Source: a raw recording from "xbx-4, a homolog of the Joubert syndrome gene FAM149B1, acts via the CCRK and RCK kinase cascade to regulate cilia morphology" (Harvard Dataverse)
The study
The authors film GFP-tagged XBX-4 in sensory cilia of live C. elegans, in wild type and in mutants of dyf-18 (the worm CCRK kinase). The deposit holds movies of amphid, phasmid and AWA cilia, with kymographs and particle velocities. All deposited recordings are included, both those used for kymographs and those filed as not moving or discarded, so movement should not be assumed here.

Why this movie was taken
It is one of several wild-type recordings of phasmid cilia, in the tail. Grey is XBX-4::GFP, expressed from the xbx-4 promoter (promoter and tag order inferred from the file name); dendrites and tissue autofluorescence may also appear. Single panel, single focal plane, one channel (488 nm), 233 frames about 0.301 s apart (0 to 69.8 s), 512 x 512 px at 0.133 µm per pixel. No stimulus is recorded; age, immobilisation and body orientation are unknown. Frames are lightly smoothed, with fixed contrast, gamma 0.5 (bright spots may clip) and no bleach correction. The stack was probably motion-aligned before deposit, so shifting black edges and whole-image jumps or rotations can be artefacts.

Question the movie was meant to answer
Where is XBX-4::GFP in wild-type phasmid cilia, and does any of it move along them, in which direction and how fast?

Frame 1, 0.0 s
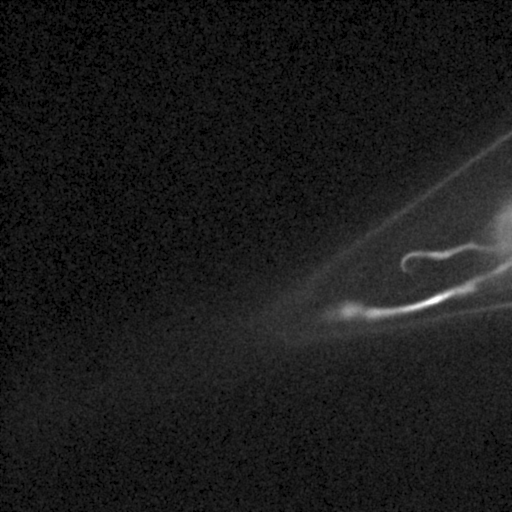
The phasmid neurons PHA and PHB sense chemicals in the worm's tail. Their cell bodies lie in the lumbar ganglia, and each sends a dendrite toward the tail tip, ending in a cilium that enters a pore formed by glia. Cilia cannot make protein, so intraflagellar transport (IFT) supplies them. From other work, kinesin-II and OSM-3 carry trains outward along doublet microtubules, OSM-3 continues alone along the distal singlets, and dynein-2 brings trains back; outward cargo speeds up from about 0.5 µm/s near the base to over 1 µm/s (PMC9300729). XBX-4 could ride these trains, diffuse, or stay anchored. The dyf-18 comparison asks whether the CCRK kinase, part of a pathway controlling cilium length and IFT, affects its behaviour.

Here XBX-4::GFP fills a bright process running toward the tapering tail. It forms a nearly continuous signal about 16 µm long, strongest midway, with a softer swelling at the tailward end. That stretch probably includes cilia and perhaps the dendrite ending, and PHA and PHB may overlap. A dimmer, hooked process may be a contralateral phasmid ending or another ciliated neuron, such as PQR, whose single dendrite ends at the left phasmid (PMC3176756). The haze at the anterior edge is probably out-of-focus cell bodies. The signal suggests a substantial resident or diffusible pool; a single frame cannot show whether some of it moves.

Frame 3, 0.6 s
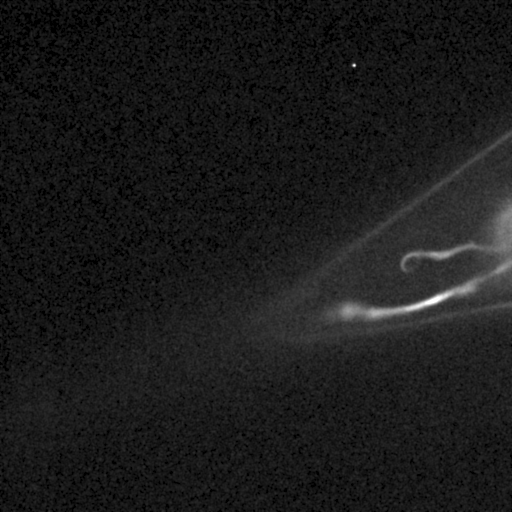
XBX-4::GFP holds the same distribution along the phasmid endings over these 0.6 s. The brighter process keeps its brightest stretch and the softer swelling at its tailward end, and the hooked process keeps its shape, so the tail itself is also still. No discrete XBX-4 particle can be followed along either process.

This does not yet argue against transport. At the roughly 1 µm/s known for IFT, a train would advance only about 0.6 µm, little more than two resolution widths, and a faint one could be lost against the dense signal already there. The steady profile shows that most of the visible XBX-4 pool does not shift together on this timescale. It could be anchored, or it could be diffusing, since molecules that exchange freely within a filled process leave its average brightness unchanged. The lone bright point lies outside the worm and appears in one frame only, so it is not a moving XBX-4 particle.

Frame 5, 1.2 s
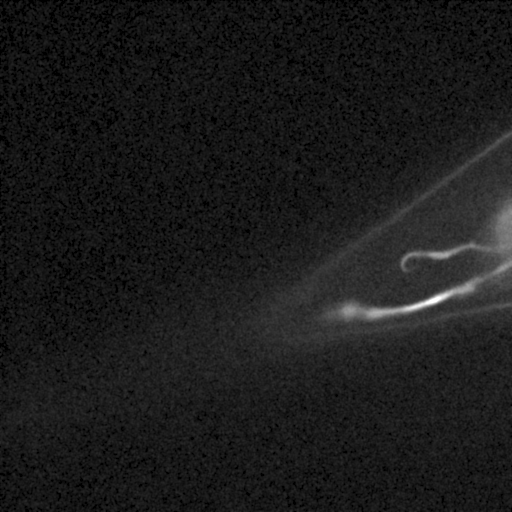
The phasmid endings keep their XBX-4::GFP in place, with no visible redistribution over this further 0.6 s. The brightest few micrometres of the brighter process, the softer swelling tailward of them and the hooked process all stay put, and small brightness differences are no larger than frame-to-frame flicker.

Across the 1.2 s seen so far, cargo moving at about 1 µm/s would have travelled roughly 1.2 µm, far enough to shift a strong, isolated peak visibly. The bright stretch is therefore not a single IFT train in steady motion. It more likely marks a lasting local enrichment, a thicker part of the process, or PHA and PHB lying over one another in the focal plane. Trains carrying only a few XBX-4 molecules could still be passing through unseen, because they would add little to this resident signal.

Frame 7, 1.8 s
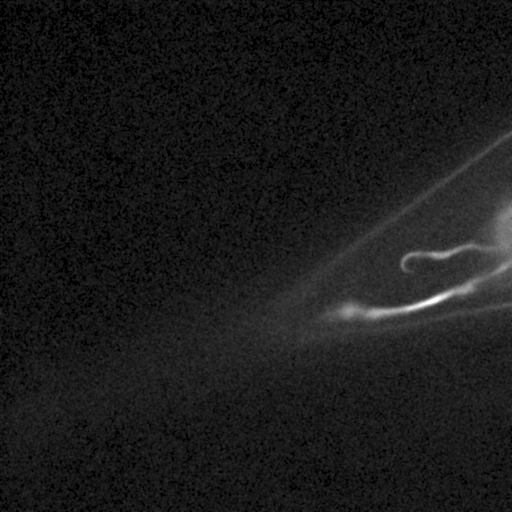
The phasmid endings still hold XBX-4::GFP in the same pattern. The bright midway stretch, the tailward swelling and the hooked process neither shift nor fill or drain beyond flicker, and no discrete particle can be followed. The hooked process is the more telling place to look, because its dimmer resident signal should hide a train less, yet no peak advances along it either.

The persistence also says something about diffusion. A soluble protein with a diffusion coefficient of a few µm²/s, a typical value assumed here, would spread over several micrometres in the 1.8 s seen so far, so a chance local excess should have flattened. The bright stretch is therefore probably maintained by binding or restricted exchange, or it simply reflects more process volume in focus. Bleaching a short segment and watching it recover would separate these; steady brightness alone cannot. Weak or infrequent transport remains possible.

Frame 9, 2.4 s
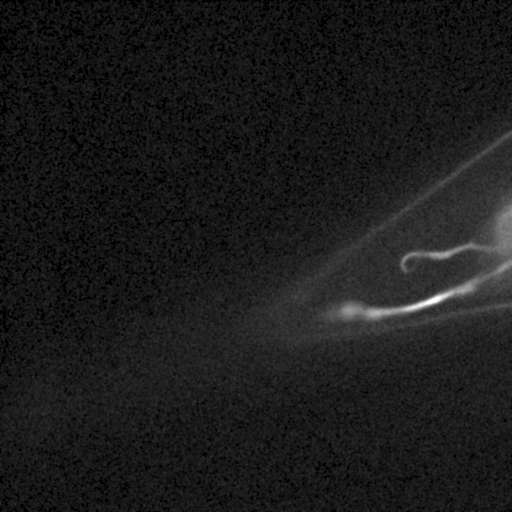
XBX-4::GFP stays in the same arrangement along the phasmid endings, with no peak advancing tailward or back toward the cell bodies. The bright stretch, the swelling and the hooked process keep their positions, and the slight change at the hook's tip is too small to separate from flicker or focus.

The fixed features matter for reading any later movement. Besides the tailward swelling, the brighter process keeps a small shoulder just anterior to its brightest part. Either could be a ciliary base, where IFT proteins gather before entry in other work, or a place where PHA and PHB separate. The labelled stretch is longer than a typical phasmid cilium of roughly 8 µm, so it probably includes dendrite or staggered endings. Without a base or transition-zone marker, tailward travel could be assigned as probably outward, but not to a particular ciliary segment.

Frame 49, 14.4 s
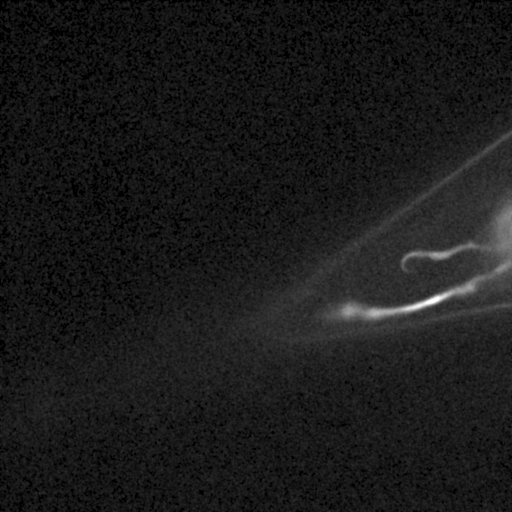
The phasmid neurons keep XBX-4::GFP in the same places after 12 s, so the layout looks like a maintained state. At about 1 µm/s, an IFT train could travel the full length of a typical phasmid cilium in roughly 8 s. Any trains present at 2.4 s could therefore have reached the tip or left by now, yet the bright stretch, the tailward swelling and the anterior shoulder remain where they were. The standing profile must reflect retained protein, local process volume, or balanced delivery and removal. Persistence alone cannot separate these.

Near 11 s the whole tail, outline included, jumps by about 0.1 µm for two frames and returns, so that step belongs to the animal or the alignment and not to XBX-4. Since then the balance of brightness has begun to shift: by 14.4 s the shoulder is about 5% dimmer than at the start, the stretch tailward of the brightest part about 7% brighter, and the hook's end about 12% dimmer. No peak travels along either process from 12.0 to 14.4 s, so a small tilt of the tail through the focal plane, with some bleaching, explains this better than XBX-4 moving tailward.

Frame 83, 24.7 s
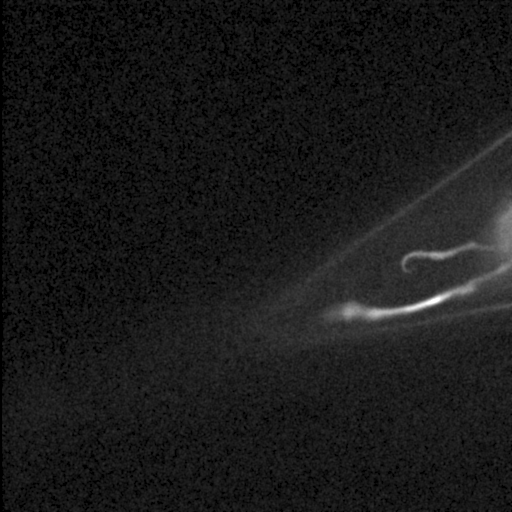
The phasmid neurons hold XBX-4::GFP at the same sites, but its brightness has tipped toward the tail end, mostly between about 12 and 17 s. The shoulder is now about 15% dimmer than at the start and the dendrite anterior to it about 10%, while the bright process just anterior to the swelling has gained about 14%. The hooked process does the same at the same body level: its anterior part dims by about 13% and the stretch before its curl brightens by about 17%. Two separate processes tipping together point to the tail tilting slightly through the focal plane, with bleaching added, and not to XBX-4 travelling tailward; no particle can be followed in the last few seconds.

The fixed positions let us test the two candidate ciliary bases. The shoulder lies roughly 16 µm from the tailward swelling, about twice a typical phasmid cilium, so it fits poorly as the base of a single cilium reaching that swelling. Dim XBX-4 signal continues about 4 µm beyond the swelling, which is short for a whole cilium starting there unless the rest bends out of focus. Staggered PHA and PHB endings, or a base hidden within the bright stretch, remain possible. Weak transport also remains unresolved.

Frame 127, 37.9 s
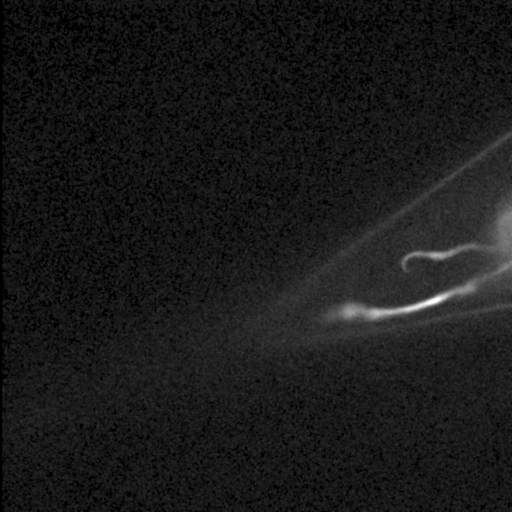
The phasmid neurons keep XBX-4::GFP at the same sites through another 13 s, while the signal slowly fades toward the cell bodies. The shoulder and the dendrite anterior to it lose a further 8–9%, the anterior part of the hooked process about 4%, and the bright stretch about 4%. The tailward parts neither gain nor lose, holding the rise they made earlier. The body's own dim glow also falls, so bleaching and a slight remaining tilt account for this better than export of XBX-4. No particle can be followed tailward or back toward the cell bodies in the last 2.4 s, and no neighbouring stretch gains signal as it would if the fading pool had moved into it.

A largely resident pool would suit a regulator that acts locally on ciliary length or IFT and need not ride trains continuously. XBX-4 has been reported to regulate the CCRK kinase DYF-18 in several sensory neuron types (PMC9391949), but acting locally from a resident pool is a guess that localisation alone cannot establish. Occasional transport of a few molecules beneath this pool would also look the same here.

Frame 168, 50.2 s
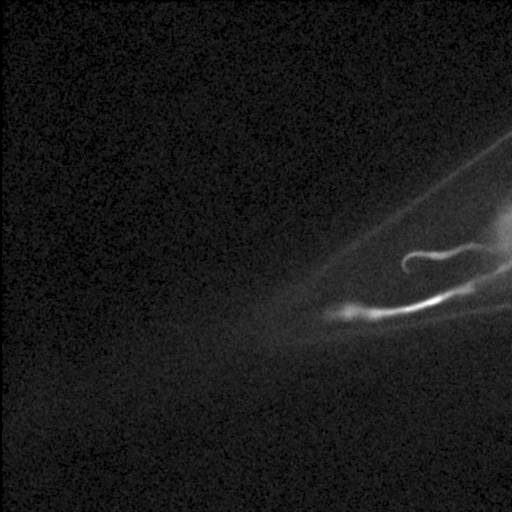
The phasmid neurons show no clear further redistribution of XBX-4::GFP over these 12 s. The dendrite, the shoulder, the bright stretch and the tailward swelling all stay within a few percent of their 37.9 s levels, the hooked process keeps its length apart from a slight change in the curl of its end, and no particle can be followed in the last 2.4 s. The dim signal beyond the swelling stands out a little more as a separate lobe, but so small a change is probably focus and not XBX-4 arriving there.

The 50 s seen so far would cover about six trips along a typical phasmid cilium at 1 µm/s. If outward delivery clearly exceeded return, signal should keep rising toward the tailward end. The process there is about 16% brighter than at the start, but most of that came as one early step shared with the hooked process and it has barely grown since, so focus explains it better than net delivery. Any transport must therefore be nearly balanced or carry little of the pool. This is a useful baseline for *dyf-18*: in other work, losing this kinase alters kinesin-2 behaviour in cilia, so a mutant might shift that balance.

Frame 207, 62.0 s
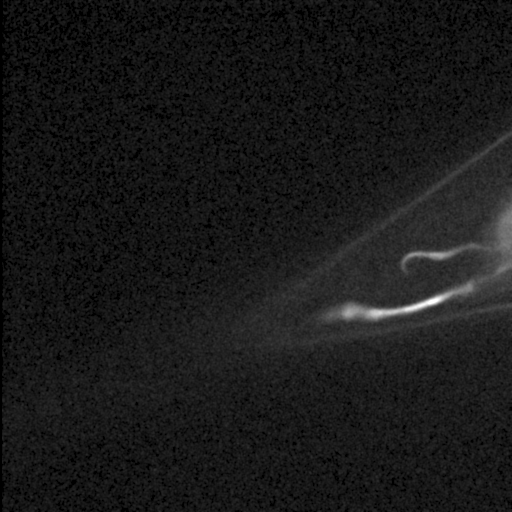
The phasmid neurons show a second tilt-like shift in XBX-4::GFP, mostly between about 52 and 60 s, while no particle can be followed along either process over the last 2.4 s. In this interval the shoulder and dendrite dim by a further 12–15% and the bright process just anterior to the swelling gains about 18%, leaving them about one third below and above their starting levels. The hooked process again loses signal in its anterior part, by about 14%, with its turning point at the same body level as in the brighter process. The dendrite also looks broader and blurrier than at the start, and the swelling narrower and sharper. Together these fit the tail rotating slightly, so that the anterior part leaves the focal plane and the tailward part enters it. Net tailward movement of XBX-4 in two separate processes at once is much less likely, although a small contribution cannot be excluded.

The dim lobe beyond the swelling brightens as part of this shift, but its visible end advances by only about 0.3 µm, so nothing suggests that a cilium has grown. About 4.5 µm of signal now lies beyond the swelling, so a ciliary base there, with its distal part leaving the focal plane, remains possible but unproven without a base marker.

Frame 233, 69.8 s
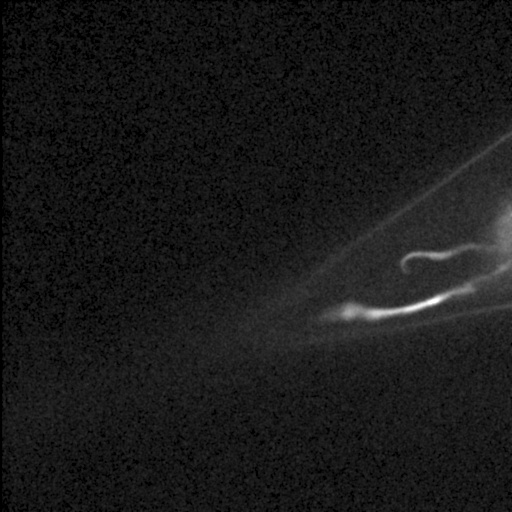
The phasmid neurons end the recording with XBX-4::GFP at the same sites and little further change in the last 8 s. The bright stretch, swelling and hooked process stay in place, and no particle can be followed over the last 2.4 s, although the whole tail twitches or is misaligned by about 0.1 µm for two frames. The dim signal beyond the swelling essentially keeps its 62 s extent, showing neither the continued lengthening expected of growth nor retraction.

The thin process leading from the shoulder toward the cell bodies is probably dendrite. It has faded by about 30% since the start, more than the body's own glow (about 15%), so both bleaching and loss of focus probably contribute. The shoulder could mark where XBX-4 becomes enriched or where a second ending joins. Without a base marker, the position of the cilium remains uncertain.

Over 70 s, the visible pool keeps its landmarks while its brightness tips tailward in both processes, best explained by tilt plus bleaching. Nothing above the noise travels along either process, so transported XBX-4 must be a minor share, roughly a tenth or less of the local signal in any one train. The recording gives no direction or speed for XBX-4 transport, and photobleaching recovery could distinguish anchored protein from exchanging protein.

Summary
Phasmid cilia depend on IFT for proteins made in the cell body, but a regulator may ride trains, diffuse or be held in place. Throughout this movie, XBX-4::GFP remained as a resident pool in the brighter phasmid process and in a dimmer, hooked process that may be PQR. The bright midway stretch, anterior shoulder and tailward swelling kept their positions from 0 to 69.8 s, but their brightness did not stay constant. Mostly at about 12–17 s and 52–60 s, the dendrite and shoulder dimmed, by about one third in all, while the process just anterior to the swelling gained about as much. The hooked process tipped in the same way, turning at the same body level, as the anterior signal blurred and the tailward signal sharpened. A slight tilt of the tail through the focal plane, plus bleaching, explains this better than XBX-4 moving tailward. Whole-tail jumps of about 0.1 µm near 11 and 68 s belong to the animal or the alignment. The lobe beyond the swelling brightened, but its end advanced only about 0.3 µm. Most visible XBX-4 is therefore retained, or its entry and exit balance; this recording cannot tell which.

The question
The movie answers this partly. The location is clear at the level of the process: XBX-4::GFP lies along the phasmid endings, including a roughly 16 µm stretch from shoulder to swelling, with about 4 µm of dimmer signal beyond. Without a base marker, I cannot divide that signal between cilium and dendrite. For movement, no track stands out from noise along either process in either direction, apart from the brief whole-tail jumps, which were left out. A steady train at about 0.9 µm/s over 6 µm should have shown if it added more than about 8% of the local signal in the brighter process, or about 12% in the hooked one. Weaker, shorter or densely overlapping trains remain possible, so I can give neither direction nor speed. Another wild-type recording does contain a small XBX-4 spot moving beside a phasmid ending, toward the cell bodies, so its absence here does not show that XBX-4 never travels.

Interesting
1. The shoulder on the brighter process and a kink in the hooked process lie at nearly the same level along the body axis. They could be matching ciliary bases or places where a second ending joins. Confidence is low. A transition-zone marker such as MKS-5, with PHA- and PHB-specific labels, would test this.

2. The hooked process keeps its curled end throughout. A similar single wavy process, separate from both phasmid pairs, appears in another wild-type tail, which argues against a contralateral phasmid and favours PQR, whose cilium ends in the body cavity beside the left phasmid (PMC3176756). I am confident of the curve and moderately confident of the cell. A PQR marker such as *gcy-36* would settle it.

3. XBX-4 is dimmer in a short gap between the tailward swelling and the bright process just anterior to it, and this lasts all movie. This could mark a narrow boundary, such as a transition zone, or a dip out of focus; the swelling is more than twice as wide as the process midway, so it probably lies partly out of focus. I am moderately sure of the gap and unsure of its meaning. A membrane or volume marker would separate enrichment from thickness, and bleaching the swelling would test exchange.

